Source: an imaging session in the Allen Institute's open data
# A motor cortex ensemble that waits after the go cue

A thirsty mouse could draw a water spout toward itself by activating one neuron in its motor cortex. A tone opened each ten-second trial, and the best policy was to activate the neuron at once. For the last two-thirds of this session the circuit did the opposite. It fell quiet after each reward and stayed quiet through the next tone. Only two or more seconds later, and typically four, did the neuron switch on, together with about a third of the recorded cells, and pull the spout in.

That collective burst was not new. The same cells produced it in much the same order before the task began, and it filled a similar share of time. The task mainly changed when the burst occurred. Over most of the session this rescheduling earned about as much water as the neuron's resting activity would have.

## The circuit and the experiment

Layer 2/3 of motor cortex is a recurrent network whose cells are active before and during movements. A brain-computer interface lets the experimenter choose which of those cells matters. In the published version of this task, mice raise the activity of the chosen, or conditioned, neuron within tens of trials, while most of its neighbours change little (Daie and colleagues, 2026, preprint).

Here 28 hand-picked cells were imaged 150 µm deep in the primary motor cortex of a three-month-old male mouse, at 58 frames per second. The mouse carried a Cas9 transgene. The records name no gene edit, calcium indicator or stage of training, so the cell types are unknown. Activity is given as the percentage rise in fluorescence above each cell's baseline.

The mouse first rested for 103 seconds with no task. It then performed 78 trials in 14 minutes and was rewarded on 67. The conditioned neuron's brightness set the speed of the spout, which had to travel 7 mm before a lick could release water. About four seconds separated a reward from the next cue, and the spout withdrew during the last 0.8 seconds of that interval. The task became harder twice. The gain, meaning spout speed per unit of fluorescence, was cut to 62% of its starting value at trial 14 and to 42% at trial 27. The signal driving the spout followed this one neuron, which confirms its identity and ties the imaging to the behaviour to within a few hundredths of a second.

One detail shapes everything else. The threshold for moving the spout lay below the neuron's baseline brightness, so the spout crept forward even when the cell was quiet, at 1.0, 0.66 and 0.39 mm per second under the three gains. At the first gain, creep alone delivered water in about seven seconds, and three trials were won without any large calcium transient. At the last gain it would have taken 18 seconds, so the neuron had to contribute.

## The conditioned neuron belongs to a burst that predates the task

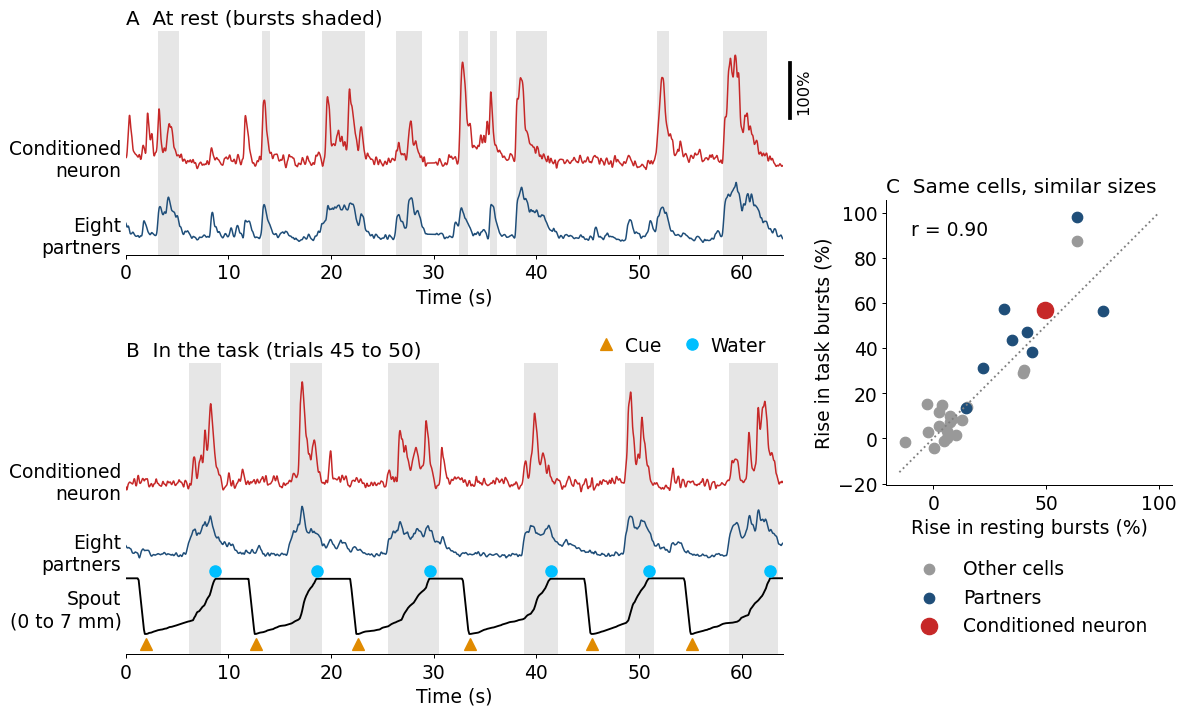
At rest, eight cells rose and fell with the conditioned neuron, with correlations above 0.5. I call them its partners, and call a sustained rise in their average a burst. Bursts came 8.2 times a minute at rest and 7.1 times a minute in the task, and lasted a median of 2.4 and 2.9 seconds. They occupied 34% of the time at rest and 33% in the task, although the short rest fixes its share only to within about ten points.

The conditioned neuron seldom acted alone. In both settings, about 90% of the time it spent strongly active (more than 50% above baseline) fell inside a burst. Its relationship to its partners, measured only at rest, predicted 61% of its variance during the task. With the traces shifted out of register, the figure was about 1% at best.

The burst also kept its composition. Eleven of the 28 cells rose by more than 20% in task bursts, and the size of each cell's contribution matched its contribution at rest (r = 0.90). The match held among the 19 cells that played no part in choosing or defining the group (r = 0.89), largely because of three strongly active ones. The conditioned neuron rose by 49% in resting bursts and by 57% in bursts at the lowest gain, a difference within the burst-to-burst scatter (p = 0.45). At least nine other cells gained more.

The mouse therefore worked the spout with an existing population pattern. Shared input, perhaps amplified by local recurrent connections, is the probable source. Movement-related activity is widespread in the mouse brain and especially strong in motor regions (Wang and colleagues, 2025). My guess is that each burst accompanies a bout of body or face movement, but no video was available to check.

## The ensemble stays quiet from one reward until well after the next cue

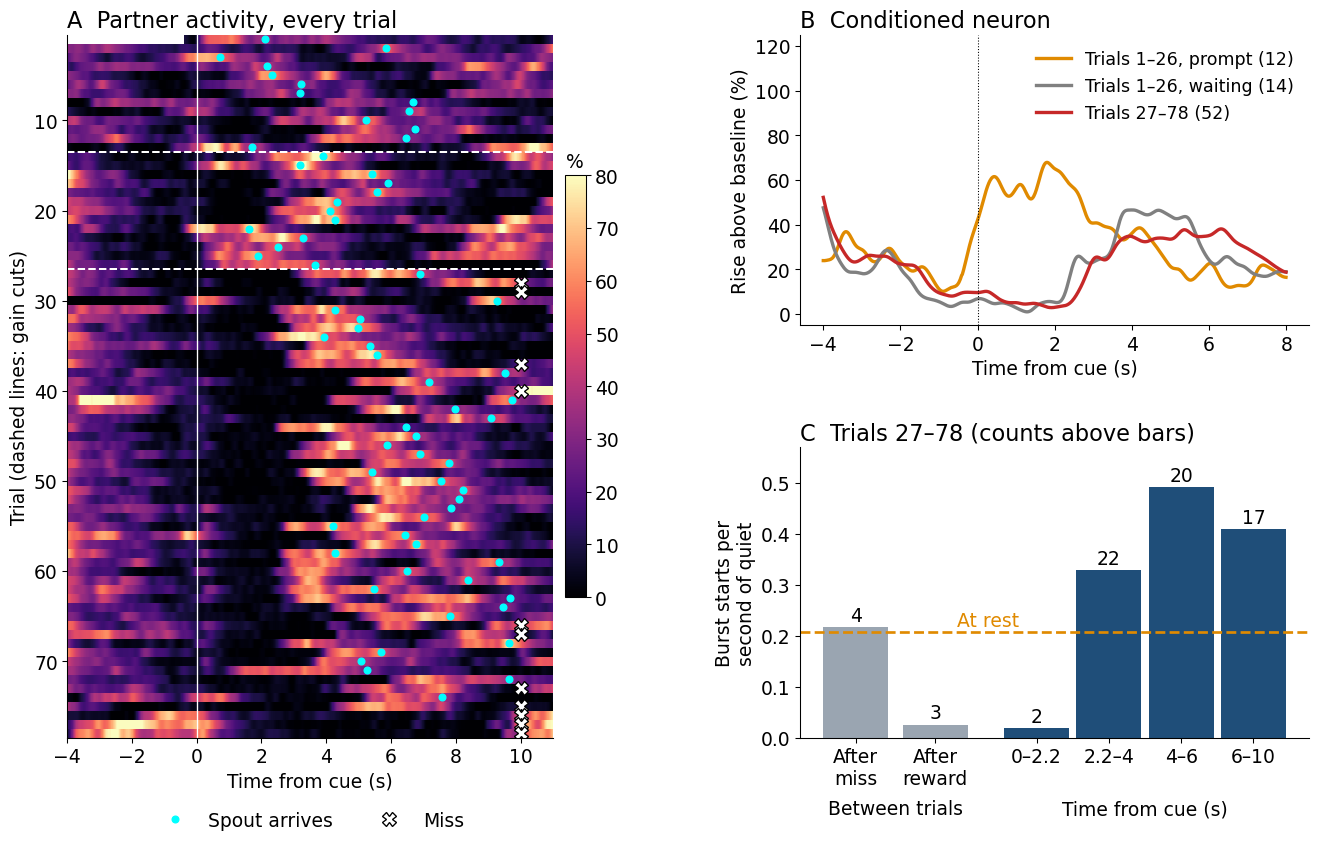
During the first 26 trials the ensemble had two modes. On 12 prompt trials it was already active one to two seconds after the cue, three times having started before the tone, and the spout arrived in a median of 2.2 seconds. On the other 14 it waited, and the spout took 5.5 seconds. The two modes tended to come in runs, and trials 22 to 26 were all prompt.

From trial 27, the first at the lowest gain, the prompt mode all but vanished. It appeared once in 52 trials. Between 0.5 and 2.5 seconds after the cue, the conditioned neuron now averaged 4% above baseline, compared with 30% in the earlier trials and 25% at rest. The first burst of a trial began at a median of 4.2 seconds.

The pause ended sharply. Across those 52 trials, only two bursts began in the first 2.2 seconds, where the resting rate predicts about 22. Per second of quiet, bursts began at a rate of 0.20 at rest, 0.02 during the pause and 0.39 in the rest of the trial. The circuit thus went from a tenth of its resting tendency to burst to about twice that tendency. I chose the 2.2-second boundary by looking at the data, but the pause held throughout, with one exception in each half of the block.

The quiet did not begin with the tone, however. Between a reward and the next cue, new bursts were already as rare, at 0.03 per second of quiet. After a miss they came at about the resting rate, with four in 18 seconds. On most trials, then, the pause was the last part of a lull that had set in with the previous reward.

Simple recovery from the previous burst does not explain it. Consider only moments when the ensemble had been quiet for two to six seconds. It began 2 bursts in 70 such seconds during the pause, 20 in 49 seconds later in the trial, and 7 in 29 seconds at rest. An after-effect of reward is harder to exclude. No burst began within the pause on the ten trials that followed a miss, which hints that the trial's start also matters, but on five of them an earlier burst was still running at the cue. The rig also required a brief lull in the conditioned neuron before starting a trial after a reward. That rule favours quiet at the cue, but it imposed nothing afterwards and also applied when prompt trials were common.

What releases the burst? One candidate is an internal timer, which could run from either the tone or the previous reward, since the two were almost always four seconds apart. In mice trained to delay a lick, frontal cortex and striatum together generate activity that times the movement (Yang and colleagues, 2025). Another is the creeping spout, which had advanced about 1 mm when the earliest delayed bursts began and might have prompted the mouse to act. Neither time nor position was constant. On waiting trials under the three gains, bursts began at medians of 3.5, 2.7 and 4.2 seconds, with the spout at 3.2, 1.6 and 1.7 mm. The first two gains supply only seven such trials each.

Nor does the session prove that the gain cut caused the change. Waiting was already in the repertoire, and the mouse was presumably also becoming less thirsty.

## Two cells rise before the burst and drop out during it

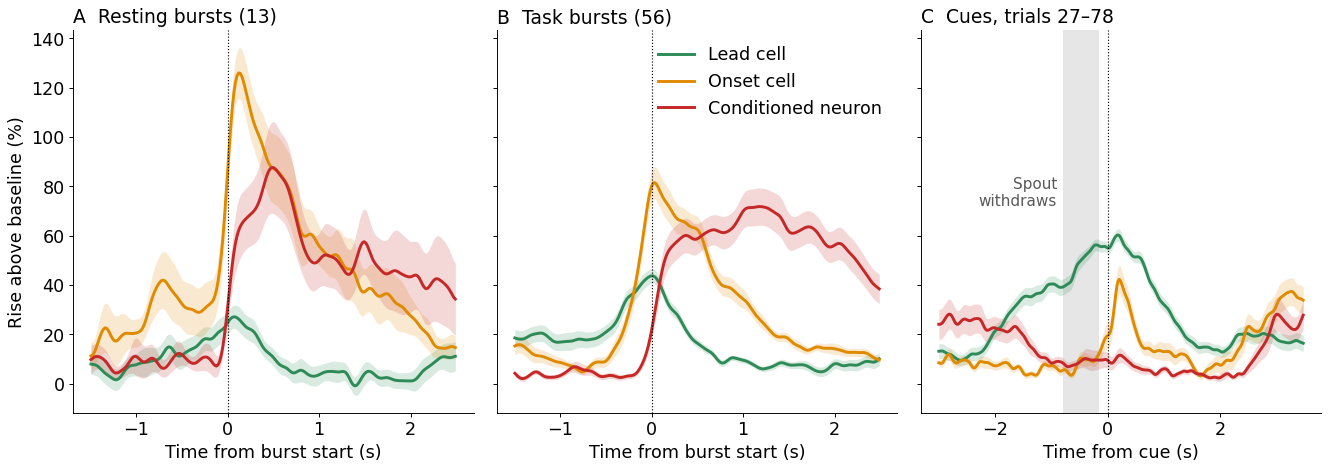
Bursts unfolded in a consistent average order over about half a second. One cell, which I call the lead cell, reached half of its rise 0.31 seconds before task bursts began. A second, weaker cell did so at nearly the same time. An onset cell followed at 0.14 seconds before the start, then the main body of the ensemble. The conditioned neuron came 0.09 seconds after the start, and the last partners at about 0.2 seconds. Among 13 clearly modulated cells, the order at rest resembled the order in the task (rank correlation 0.84).

The two earliest cells then reversed. The lead cell climbed from 18% to 32% just before task bursts, rising ahead of 40 of 56 well-separated bursts. It fell to 7% while the ensemble was fully active. Its companion went from 8% to 15% and then to zero. The lead cell also rose ahead of 11 of 13 resting bursts, with a similar though loosely measured lead of 0.29 seconds, so its head start needs neither cue nor reward.

This resembles the handover from preparation to execution known in motor cortex, with the conditioned neuron on the execution side. The early cells could be inhibited by the ensemble once it is running, or could simply lose their input. Order does not establish a connection, and differences in calcium kinetics could account for the smaller lags. The lead cell was also a weak predictor. Its level distinguished an imminent burst from continued quiet only 61% of the time, where chance is 50% and shifted traces reached 59%. At most it is one small part of whatever starts a burst.

## The tone reaches the onset cell but not the conditioned neuron

The lead cell was most active around the start of each trial, but the tone did not drive it (panel C above). At the lowest gain, it climbed from 11% to 38% between trials, and rose further as the spout withdrew. It stood at 57% when the cue came, above the roughly 40% it showed at the start of an actual burst. The tone added only 2 percentage points (p = 0.54), and within two seconds the cell had sunk to 14%.

The onset cell did respond. It jumped by 26 points, peaking 0.17 seconds after the tone. Three other early members of the burst gave smaller, intermittent responses, averaging 11 to 18 points. The pause is therefore not a failure of the trial's start to register in this patch of cortex, although the response could reflect a twitch at the sound as easily as an aborted burst. The conditioned neuron changed by 1 point (p = 0.62). That may be partly by design, since in the published task conditioned neurons are chosen for weak responses at the start of a trial.

Daie and colleagues found that activity before the trial behaves like motor preparation, that more of it predicts shorter trials, and that learning reroutes it toward the cells controlling the conditioned neuron. The lead cell has the right timing for such a role, yet its level before the cue said nothing about how long the ensemble would wait (rank correlation 0.03). One guess is that this rerouting had not taken hold here. Another is that a separate gating input blocked the spread. The climb itself need not mean anticipation, because the cue came at a nearly fixed delay after the last trial and the cell could have been rebounding from the previous burst.

## The neuron's rise in activity did not last

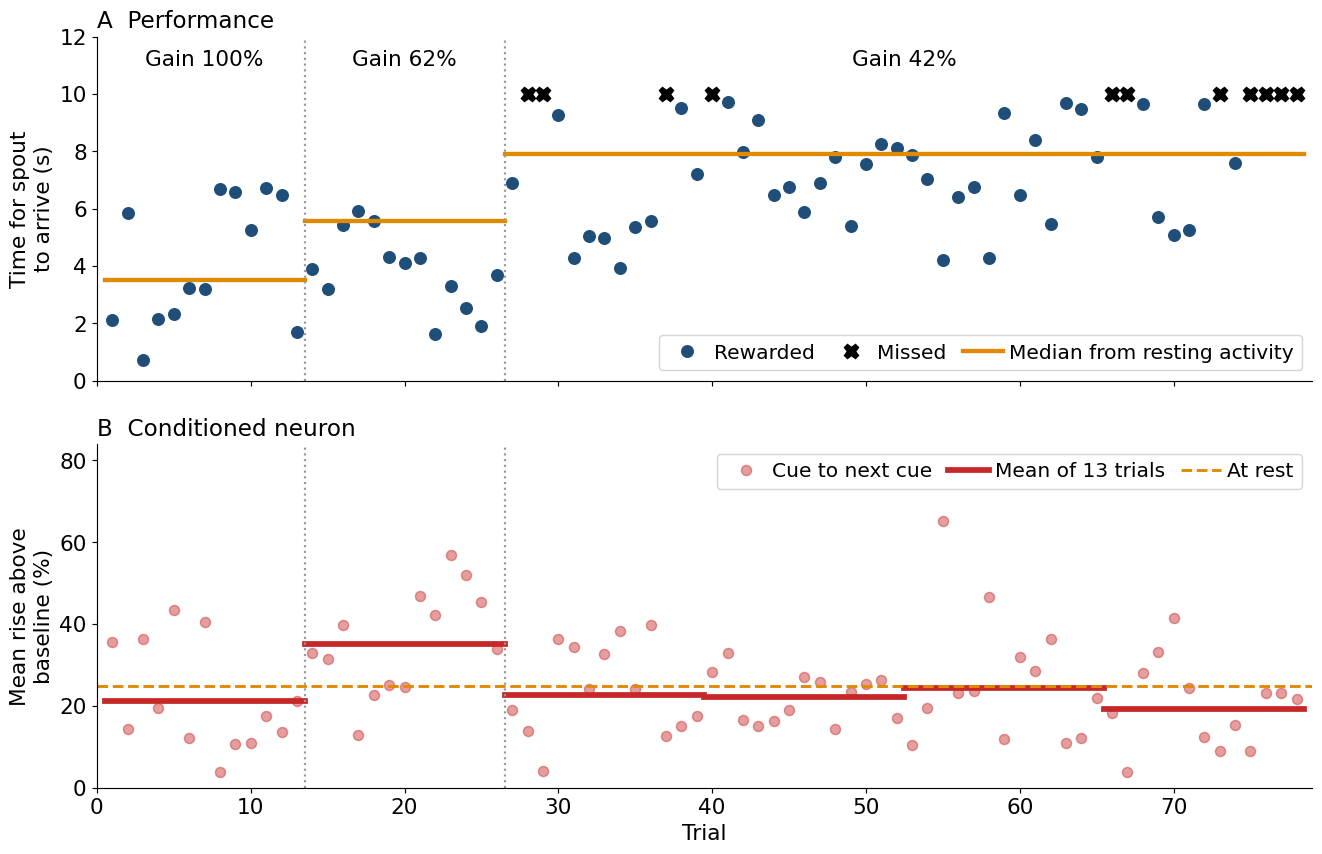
The first gain cut was followed by what looks like learning. The conditioned neuron's mean activity rose from 21% in trials 1 to 13 to 35% in trials 14 to 26. Every trial was rewarded, and the spout arrived in a median of 3.9 seconds. Resting activity, played through the same rule for moving the spout, would have needed 5.6 seconds.

After the second cut, when more activity was most needed, the mean fell to 22%, slightly below the resting 25%. The mouse won 41 of 52 trials, or 79%. Resting activity started at arbitrary moments would have won roughly 70% to 85%, depending on how the rig and a small difference in baseline brightness are modelled. Median trial length was 7.8 seconds, against about 8 seconds for resting activity. The mouse did better in trials 27 to 65, winning 35 of 39, although the short resting record makes all these benchmarks rough.

Timing helped little. The neuron's own task activity, shifted at random against the cues, typically won 37 trials, with a range of 32 to 42 covering most shifts. The real performance lies near the upper edge of that range, an advantage too small to be sure of (p = 0.1).

The likely reason is that the spout adds up activity over ten seconds. Moving a burst from the first two seconds to the middle of the trial barely changes the total. Creep, which amounted to about 44% of the travel even at the lowest gain, further weakened any penalty for waiting. A high success rate is consequently poor evidence that this neuron had been conditioned.

## On misses, the burst came late or the neuron barely joined it

The ensemble began a burst on 10 of the 11 missed trials. It did so at a median of 6.7 seconds, compared with 3.6 seconds on rewarded trials at the same gain (p = 0.001). The spout typically needed another 2.6 seconds after a burst began, so the five bursts that started after seven seconds left little or no margin.

The other five began in good time, by about six seconds, but the conditioned neuron took little part. It reached a median of 18% over their first 2.5 seconds, against 61% in timely bursts on rewarded trials, while its partners reached 41% against 50%. The neuron seldom acted without the ensemble, but the ensemble could burst almost without the neuron. Two misses were very near, with the spout stopping about 0.1 mm short while the mouse licked at it.

Seven misses fell in the last 13 trials. The ensemble still spent 35% of its time bursting, but its first burst had slipped from 3.5 to 5.3 seconds after the cue. The conditioned neuron's activity within bursts also fell, from 58% to 40% (p = 0.02), while individual partners changed in both directions. On the final three trials the bursts began at 9.7, 9.7 and 9.5 seconds, and spent themselves after the deadline.

The circuit had kept its ability to burst while losing useful timing and recruiting the neuron less reliably. Fading motivation is the simplest explanation, although the mouse still collected every reward it earned. A slow shift in focus is unlikely, because the neuron's baseline held steady and it joined those last three bursts at full strength.

## What else could produce these signals

The traces were not corrected afterwards for brain motion or for the glow of surrounding axons and dendrites. Sideways motion does not account for the bursts. Displacement averaged about 1 µm in their first second, and the conditioned neuron still reached 57% when no shift was detected. Motion in depth was measured too noisily to test. The brain moved most during drinking, by about 5 µm. A few cells brightened or dimmed below baseline at that time, and I would not call those changes reward responses.

A field-wide glow is also insufficient. Four nearly silent cells changed by 5% or less during bursts, and the two earliest cells went down. Removing the signal of the silent cells left the correlation between the conditioned neuron and its partners almost unchanged (0.73 to 0.72). No two traces shared appreciable frame-to-frame noise, which argues against one cell body being counted twice.

Body movement and arousal remain open explanations for both the burst and the pause. The mouse sat in a tube, so running was not measured, and cell positions were unavailable. The cells were hand-picked, so the ensemble's share of them is not an estimate for layer 2/3 as a whole.

Within those limits, this one session separates three properties of a cortical pattern. Its membership and internal order carried over from rest, its overall amount stayed similar, and its timing became locked to the cycle of reward and cue. That rhythm placed the very activity the task rewarded several seconds into each trial.

